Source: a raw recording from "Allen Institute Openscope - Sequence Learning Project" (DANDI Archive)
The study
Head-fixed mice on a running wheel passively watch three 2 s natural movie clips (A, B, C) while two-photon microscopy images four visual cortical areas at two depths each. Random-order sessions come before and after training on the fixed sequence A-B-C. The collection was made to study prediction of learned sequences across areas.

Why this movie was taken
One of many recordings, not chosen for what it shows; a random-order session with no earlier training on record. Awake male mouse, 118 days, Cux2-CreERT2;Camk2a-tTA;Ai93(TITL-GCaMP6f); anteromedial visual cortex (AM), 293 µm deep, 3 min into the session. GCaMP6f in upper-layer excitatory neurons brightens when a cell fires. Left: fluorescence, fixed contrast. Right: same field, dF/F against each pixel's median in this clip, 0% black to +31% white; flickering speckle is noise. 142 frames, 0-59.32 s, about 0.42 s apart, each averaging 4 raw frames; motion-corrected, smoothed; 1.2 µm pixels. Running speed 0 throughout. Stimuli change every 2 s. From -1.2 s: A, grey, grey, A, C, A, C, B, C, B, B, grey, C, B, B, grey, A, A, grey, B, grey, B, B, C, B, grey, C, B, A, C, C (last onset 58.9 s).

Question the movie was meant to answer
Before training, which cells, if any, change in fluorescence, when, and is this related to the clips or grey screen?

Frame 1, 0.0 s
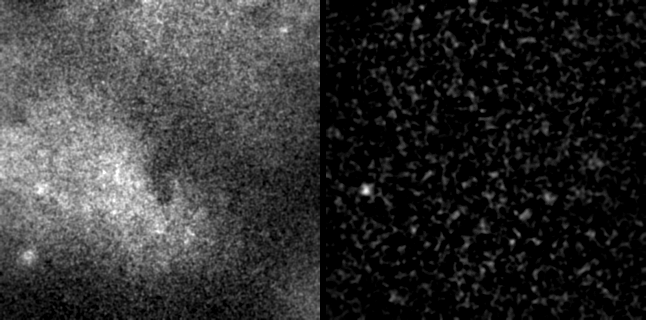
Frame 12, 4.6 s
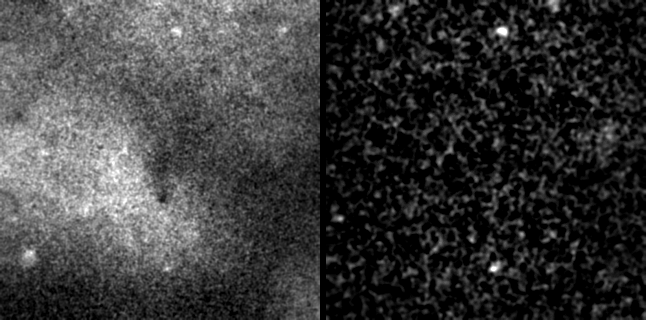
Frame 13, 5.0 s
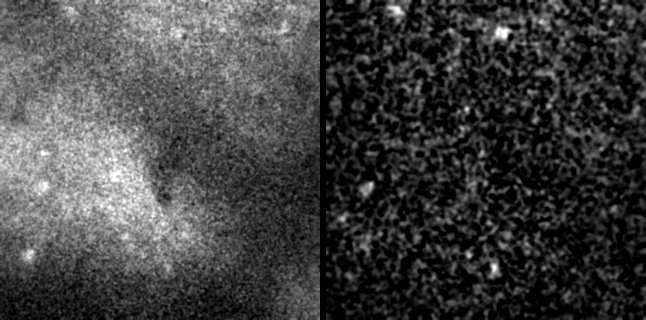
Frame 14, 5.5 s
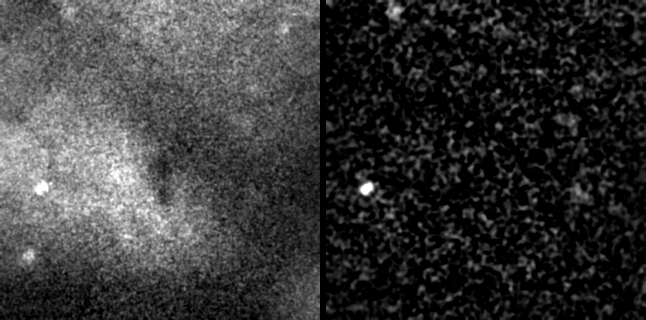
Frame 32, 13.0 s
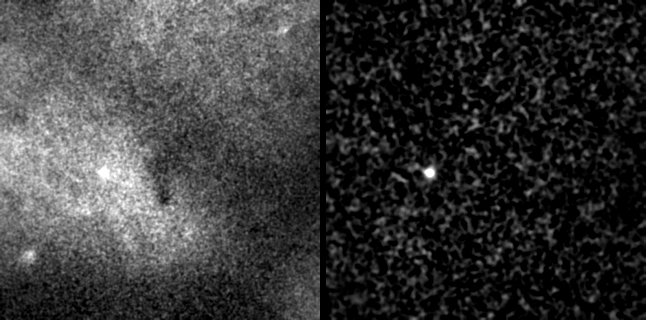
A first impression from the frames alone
The A-candidate neuron fires when A follows grey and is silent when A follows a clip. Seen: this cell fires in the A clips from 4.8 and 30.8 s, both preceded by grey. It gives no clear rise in the A clips from 8.8 s (after C), 32.8 s (after A) and 54.9 s (after B). It was also active in the first A, whose predecessor is not listed. So what the notes call unreliable A tuning sorts perfectly by context in the five known cases. Inference: adaptation by recent patterned input, or a preference for the grey-to-A change, could gate the response. Context dependence before any training would matter for later claims about learned sequences. Only five cases exist and the split was noticed afterwards.

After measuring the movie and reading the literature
One neuron's response to clip A varies
One brain cell brightened strongly in the two A clips that followed a grey screen and much less in the three that followed another clip, but about one cell per movie would be expected to show such a split by chance.

The test that matters could not be run: this cell's responses to A by preceding stimulus over the session. Only one minute is available, with five usable A trials. The test that could be run came out against the context reading.

What is seen. One AM cell prefers A. Its only frames above 3 SD lie in A clips or the decay just after one: 0.0 s, 5.05-7.15 s and 31.55-31.97 s. Circular shifting gives p = 0.007, with the caveat that the cell was picked for this. It was strong in 2 of 2 A clips after grey (mean dF/F 0.276, 0.111) and weak in 3 of 3 after a clip (0.042, 0.024, 0.040). 'Silent' goes too far: together the three weak trials exceed 23 non-A windows (p about 0.001 with neuropil subtraction, 0.01-0.04 without), a score reached in only 0.03% of other tissue positions. The response is graded.

Could processing have made it? Motion and focus do not separate the trials. Display clipping affects mainly the 4.8 s response and only shrinks it. Frame averaging treats all trials alike. The short excerpt is the real hazard: few trials make perfect splits easy.

How easy? Among 13 responding cell-clip pairs in this movie, 0.83 perfect grey splits are expected by chance and 1 was found, this cell; at least one would turn up in 58% of such movies. Over four random-order movies 10 of 132 pairs split perfectly, against 12.5 expected. So the split needs no cause. These are mostly other cells and single grey trials, so a rule peculiar to this cell is not excluded.

Two results lean the other way. Mean A response was higher after grey in three of four movies, though about half the cells went each way. And in a training movie that registers to the same field, where A always follows C, the mapped position shows no strong response in ten A clips, only a marginal excess. That fits suppression after a clip, but equally drift, training or a missed plane.

Recency of A explains 8.8 and 32.8 s but not 54.9 s. Arousal and gaze are untested.

The nearest paper opened, PMC8397750, describes stochastic movie episodes of variable gain in mouse V1, which would make this ordinary; adaptation by recent patterns is also known in mouse V1 (PMC3789212; PMC12803279). No source paper was found.

Judgement: a real, variable A response (about 68% ordinary unreliability); gating by grey, about 16%, remains only a question for the full session.

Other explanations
1. Adaptation by preceding patterned input, so A is stronger after grey. For: 2/2 v 0/3 strong; a reduced, non-zero response after clips fits gain reduction; no strong response to C->A in the training movie of the same field. Against: n = 5, post hoc; splits no commoner than chance. The count does not rule out a rule peculiar to this cell. About 16%.
2. Stimulus-specific adaptation by recent A, or slow decline. For: A at 8.8 s began 2 s after an A ended, A at 32.8 s at once; sizes fall broadly (0.276, 0.042, 0.111, 0.024, 0.040). Against: A at 54.9 s was weak and A at 30.8 s strong, both about 20 s after the last A. About 8%.
3. Arousal, pupil or gaze. Running is 0 throughout; no eye data, untested. About 6%.
4. A preference for the grey-to-A change itself; not separable from 1 here. Grey->B (2) and grey->C (2) gave no rise, so not a general onset response. About 1%.
5. Motion, focus, neighbour or display. Shifts below 1 px; neighbour at (178,41) has its own trace; clipping only shrinks the largest response. Below 1%.

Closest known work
Nearest: PMC8397750 (opened, passages): mouse V1 L2/3 cells answer natural movies with sparse, temporally precise but stochastic episodes of variable gain. Same: a cell answers a clip at one time on some repeats. Differs: V1, and every repeat begins with 5 s grey, so the predecessor was constant.
PMC3789212 (opened, passages): contrast adaptation in mouse V1, strongest when adapter and test match. Differs: V1, electrophysiology, gratings, prolonged adapters.
PMC12803279 (opened, passages): mouse V1; calls stimulus-specific adaptation rapid and very strong. Differs: V1, short items.
PMC10849505 (opened, passages): mouse V1 L2/3 grating sequences; slow within-session drift, authors list adaptation and arousal among causes.
PMC8295255 (opened, passages): rat visual areas; adaptation can shape responses to movies. No predecessor test in the passages read.
Left as new: only an AM cell with clip responses gated by grey, which is not established here.

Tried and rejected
Correction to my first draft, which said no A-preferring cell elsewhere sorts by grey: by rank one of the five does, AM other mouse (111,30) does not but (175,145) does (grey 8.8 Z above A 6.0). The proper count replaces it. Cell-clip pairs with a response above 2 Z whose every after-grey trial exceeds every after-clip trial: main 1 of 13 (expected 0.83), AM other mouse 3 of 55 (5.31), PM same mouse 5 of 32 (4.62), V1 1 of 32 (1.72); total 10 of 132 against 12.49, P = 0.82. The reverse split occurs 8 times. Seven of the ten are movies with a single grey->A, or grey->B, trial, and 8 of the 9 outside the main movie rest on one grey trial, so the test is weak for any one cell; pairs are not fully independent. It does find the case at issue.
Population test: cells with larger A response after grey: main 10/20, AM 19/35, PM 17/34, V1 20/37. Against my reading: mean Z for A was higher after grey in three of four movies (0.39 v 0.14; 1.78 v 0.68; 0.58 v 0.24; V1 0.18 v 0.26), but this rests on 1-3 grey trials and a few large cells; B and C show no consistent sign.
A-preferring cells elsewhere: (140,152) grey 0.3, B 5.2, C 4.2; PM (14,307) grey 0.1, two of three A->A trials 5.2 and 4.8; V1 (51,167) grey 1.5, 0.7, 2.8, C 2.1, B 0.5.
Training movie, same field: local correlation 0.83 at offset (-8,+10), median -0.03; both neighbours map within about 3 px despite nominal 293 v 269 um. At the mapped spot no strong response in ten C->A trials (largest trial mean 0.04; A minus non-A 0.015, p = 0.02 there, weaker at most other offsets); the only frame above 3 SD (0.136) is 0.4 s into an A. The same measure detects the neighbours at 0.23 and 0.32. Cell identity is unproven; day, training and predecessor are confounded. 
Averaging 4 raw frames blurs timing to 0.42 s but treats all A trials alike. One minute of the session is the excerpt, and this is what most limits the case.

